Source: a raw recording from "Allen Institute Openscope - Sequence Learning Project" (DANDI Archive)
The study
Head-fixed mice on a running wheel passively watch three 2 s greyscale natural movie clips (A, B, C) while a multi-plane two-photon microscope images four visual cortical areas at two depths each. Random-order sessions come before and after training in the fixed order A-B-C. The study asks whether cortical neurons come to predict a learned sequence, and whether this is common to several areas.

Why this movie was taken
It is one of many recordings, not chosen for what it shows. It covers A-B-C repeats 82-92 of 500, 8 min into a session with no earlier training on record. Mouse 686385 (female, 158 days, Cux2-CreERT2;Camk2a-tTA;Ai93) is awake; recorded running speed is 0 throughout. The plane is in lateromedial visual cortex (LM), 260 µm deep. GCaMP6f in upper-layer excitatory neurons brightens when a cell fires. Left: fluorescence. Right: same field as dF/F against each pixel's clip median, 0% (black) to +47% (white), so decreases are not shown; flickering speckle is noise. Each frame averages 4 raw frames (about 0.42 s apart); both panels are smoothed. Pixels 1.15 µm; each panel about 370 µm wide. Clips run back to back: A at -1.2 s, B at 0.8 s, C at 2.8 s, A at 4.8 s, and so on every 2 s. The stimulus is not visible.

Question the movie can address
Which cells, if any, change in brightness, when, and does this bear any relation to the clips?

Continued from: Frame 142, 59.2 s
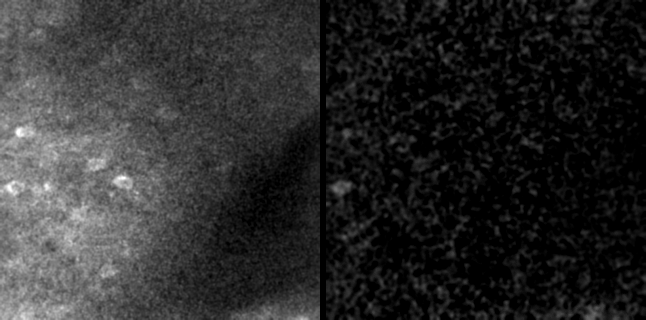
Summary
Upper-layer LM neurons fire sparsely. Spikes admit calcium, GCaMP6f brightens within about 0.1 s, and the signal fades as calcium clears and unbinds. Over about ten A-B-C repeats, activity passed among small, changing sets of cells separated by near-silence (42.4, 50.0 s). The strongest evidence for bursts is sudden somatic brightening followed by stepwise decay in a stable view: the ring cell at 2.1, 19.8 and 23.9 s, an upper neuron from 48.7 to 50.0 s, and the neuron at the cluster margin around 57 s. Thin processes brightened with some somata, including at 6.3 s and around 57 s, probably dendrites loaded by back-propagating spikes. The constantly bright ring-shaped neuron added to its high baseline repeatedly between 22.7 and 42 s. At 14.3 s at least three distant cells brightened together; the surrounding tissue kept its place and fine pattern, so synchronous firing is more likely than brain movement. By 59.2 s only an edge cell remained clearly raised.

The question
Most cells change brightness without a reliable relation to the clips, but one does better. The upper neuron rose within about half a second of the A-B boundary in five consecutive repeats (24.8, 30.7, 37.0, 43.3, 48.7 s), with at most a hint at 18.9 s, no clear rise there in the first three repeats, and none in the last. No other active cell matched it: its repeat-to-repeat similarity was 0.41, against 0.29 for the 95th percentile of the best value anywhere in the field after shuffling clip timing (p about 0.003). This is evidence for a response near the A-B transition, from one neuron in one minute. Each frame pools 0.42 s, so late-A firing and a fast B response cannot be separated. Other candidates failed: the bright ring's late-C rise stopped recurring, the elongated cell fired in all three clips, and the ring cell burst in B and then in A. A fixed order cannot separate visual tuning to A or B from prediction of B, and about 80 repeats had already been shown, so some early learning is possible. In V1, effects of sequence training have been studied over four days of 500 presentations each (PMC10849505).

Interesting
1. The upper neuron was tied to one moment yet present in only about half of the repeats, in a continuous run, and varied at least threefold in size. In V1, movie responses are brief, well-timed episodes whose strength varies across trials (PMC8397750). A slow change in arousal, adaptation or learning could open and close such a run. All 500 repeats, pupil size and the random-order sessions would test these; only a response that needs A before B would suggest learned order.

2. Two neighbours about 40 µm apart fired in turn around the end of two successive Bs (near 45 and 51 s), but in opposite order. Another pair about 30 µm apart fired in turn at 55.5-55.9 s. This could reflect shared input, local connections or chance, but not a fixed chain. Confidence is low. Lagged correlations against distance, compared with shuffled data over all repeats, would test it.

3. One ring-shaped neuron stays bright throughout yet still rises above its own median. It could fire tonically, or simply contain more indicator; its dark nucleus gives no obvious sign of nuclear filling. I am confident of the high baseline, not its cause. Targeted electrical recording, or a calcium-independent co-label, would separate these.

4. Tissue-wide lifts of 2-3% occurred without running or a visible shift (14.3, 18.1 s). Neuropil activity, perhaps linked to arousal, is the likeliest cause, though a small depth change below detection remains possible. Face and pupil video and the simultaneously imaged planes could test this.

